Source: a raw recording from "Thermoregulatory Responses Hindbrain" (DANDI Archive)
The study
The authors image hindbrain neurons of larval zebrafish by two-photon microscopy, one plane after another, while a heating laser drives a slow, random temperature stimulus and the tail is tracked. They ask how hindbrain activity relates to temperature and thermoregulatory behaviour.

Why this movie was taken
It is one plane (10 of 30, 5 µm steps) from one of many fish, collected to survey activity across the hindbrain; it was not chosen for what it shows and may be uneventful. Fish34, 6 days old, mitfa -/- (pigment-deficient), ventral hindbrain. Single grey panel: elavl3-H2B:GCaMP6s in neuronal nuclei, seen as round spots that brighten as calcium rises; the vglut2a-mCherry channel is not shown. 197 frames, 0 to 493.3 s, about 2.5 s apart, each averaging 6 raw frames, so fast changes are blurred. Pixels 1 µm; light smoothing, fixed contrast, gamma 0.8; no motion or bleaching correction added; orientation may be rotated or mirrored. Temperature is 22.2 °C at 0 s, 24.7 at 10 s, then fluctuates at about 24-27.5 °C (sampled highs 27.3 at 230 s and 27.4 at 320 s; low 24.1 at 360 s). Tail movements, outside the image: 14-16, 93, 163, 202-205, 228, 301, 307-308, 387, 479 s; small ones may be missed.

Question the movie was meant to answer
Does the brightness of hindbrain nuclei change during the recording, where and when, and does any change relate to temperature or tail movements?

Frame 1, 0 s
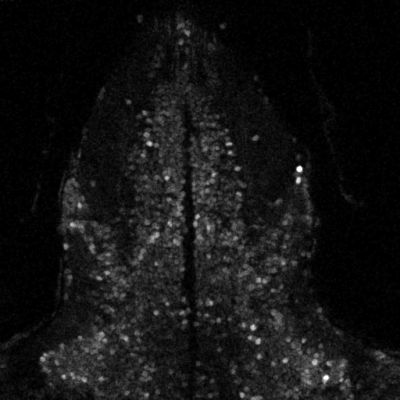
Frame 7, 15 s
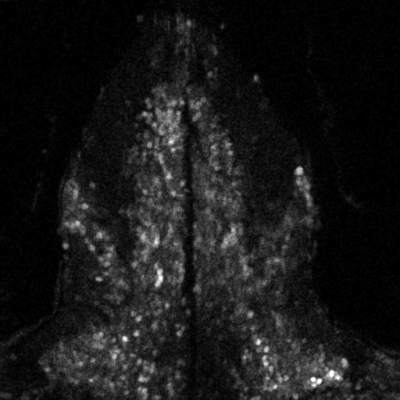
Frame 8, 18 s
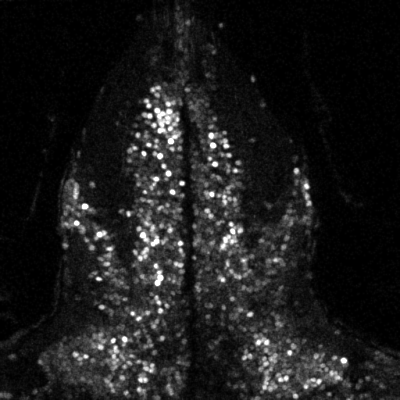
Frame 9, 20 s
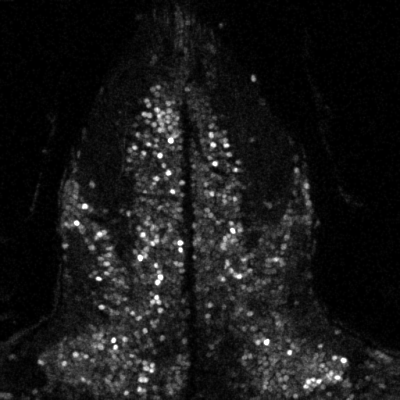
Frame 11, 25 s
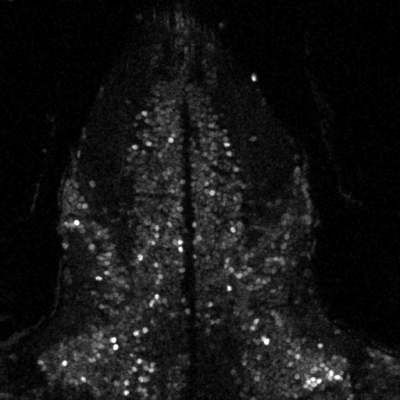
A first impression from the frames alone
Tonically bright lateral-edge pair dims after every swim. Seen: both nuclei are bright between swims, dim as neighbouring edge nuclei flare (18, 204-211, 310-320, 390, 481-493 s), then return over seconds to about 20 s. The dip is shallower after smaller waves. Both members change together, which suggests a shared input. Inference: tonic firing is silenced by a graded swim signal. Known: motor corollary discharge inhibits lateral-line sensory pathways in larval fish, so a sensory or efferent-related identity is one option, but position alone cannot establish it. Exception: the pair also looks weak at 267 s with no detected swim, when the tissue texture differs slightly, so depth can affect it or a small movement was missed.

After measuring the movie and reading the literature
Two edge hindbrain cells dim after swimming
In one larval zebrafish, two neighbouring nerve cells at the side edge of the hindbrain stay bright at rest and dim after all nine recorded tail movements, almost completely for several seconds after the strong ones; in one of five other fish, cells at a similar place on both sides also dimmed after five of five movements, but less cleanly.

The cause could not be tested: the red channel, neighbouring planes, a paralysed fish and cell markers were not available. What follows is what the pixels show.

Most hindbrain nuclei in this plane brighten when the tail moves. Two neighbouring nuclei at the right edge do the reverse. They are bright at rest, share a time course (r = 0.92), and dim after 9 of 9 movements, two of which overlap. After the five strongest movements about three quarters or more of the signal goes; after weak ones a quarter to a half. Dip depth follows the population wave (rho 0.83-0.90 over eight events). In 111 rest frames comparably deep corrected dips occur in none for the upper cell and once for the lower.

Focus was the main worry, and it is partly real. Depth wobble explains the dips at 110-118 s and 254 s and part of 267 s, the exception the first reader noted. A model trained on rest frames, using other tissue, captures these, even from the opposite side. Every one of 25 post-swim frames falls inside the depth range seen at rest, yet the pair is far darker than predicted. Two measurements go the other way or are weak: single-frame matching is poor and fails for the lower cell after one weak movement, and the 267 s dip leaves a residue. Averaging six raw frames blurs fast change but would not create a loss lasting several seconds; display clipping only hides plateau variation; single-plane imaging leaves local edge deformation open.

The floor is held until about 10 s after a strong movement. Given a slow nuclear indicator, a pause in firing of several seconds is inferred, not seen. There is no relation to temperature at rest. The pair is not the only suppressed site: some nuclei near the lower edge also drop.

Of five other fish, one has candidates. In Fish39 the two most suppressed of 371 nuclei lie about 105 um either side of the midline, and both dim after 5 of 5 movements with depth corrected. But both also fall without swims, and positions were not registered across fish. Two other ventral fish show none.

Lateral-line inhibition during swimming has the right sign but ends within 100 ms of a burst (PMC6947483). Some hindbrain turning cells decrease after contralateral turns (PMC4841782). The position and long graded pause in these two cells is what is left as new, so I call it a new case of a known kind.

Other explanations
1. Focus change after movement as main cause: about 10%. Focus explains most rest dips, but post-swim depth scores are within the rest range and the model predicts 0.66-0.85 where 0.13-0.22 is seen after the five strong movements. A local edge deformation remains possible; it is least excluded for the lower cell after the weak 163 s movement.
Within real calcium change (shares of the remainder are judgement, untested):
2. Central motor corollary discharge: about 30%.
3. Sensory feedback or an internal-state, postural, respiratory or cardiac pause after movement: about 35%; the long pause suits it.
4. Lateral-line afferent pathway under efferent inhibition: about 10%. Sign and grading fit (PMC6947483), but release recovers within 100 ms of a burst and afferent rate in surface cavefish is back to pre-swim level after the swim (PMC9246366), against several seconds here.
5. Slow spontaneous rhythm reset by swims: about 10% for the main pair (0-1 of 111 rest frames deeply low) but a serious rival for Fish39.
6. Temperature, bleaching, clipping, registration: together below 5%.

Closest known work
Nearest in mechanism: PMC6947483 (opened, passages): in larval zebrafish, swim-coupled efferents reduce spontaneous hair-cell release and afferent output, in proportion to motor spikes. Same: graded drop of tonic signal with swimming. Differs: synapses, not these cell bodies; recovery within 100 ms.
Nearest in data type: PMC4841782 (opened, passages): contralateral ARTR and Rh4 hindbrain cells decrease after turns, with calcium effects over seconds. Differs: turn-direction dependent, larger alternating groups, other positions (direction could not be tested here).
PMC9246366 (opened, passages): surface cavefish afferent rate falls 71% in swims, then returns.
PMC6134141 (opened, passages): hindbrain imaging in swimming larvae; swim-active clusters and a cerebellar stimulus-suppressed cluster, no lateral-edge match in the passages.
PMC13583002 (opened, passages): interoception with motor regressors; no match in the passages.
Abstracts only: PMC4569702, PMC8255702, PMC5444900.
What is left as new: the lateral-edge ventral position and the several-second, wave-graded pause in two cells; not found in these passages, but the search was limited.

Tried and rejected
Focus as the cause of post-swim dips: rejected by the rest-trained model, accepted for most rest dips. Sideways displacement: within a disc round the pair the maximum falls from 0.91-1.0 to 0.25-0.43, so the cells did not merely move in the plane. Temperature: no relation. Uniqueness of the pair: rejected. Other nuclei near the lower edge also drop (raw, not depth-corrected); with all swims required, (238,380), (76,382), (232,372) and (60,369) rank before the upper cell of the pair, while with the large swims only the pair ranks first. Left counterpart in the main movie: none. Rest-frame matching: direction agrees in 17 of 18 cell-events but matches are poor. Fish39 neighbours: (308,174) also dips (0.31-0.59, depth model poor, r 0.28) and (304,183) does not (shift p 0.76), so only some edge cells there behave this way. Not pursued: the edge spot at (255,77) that brightens after swims.

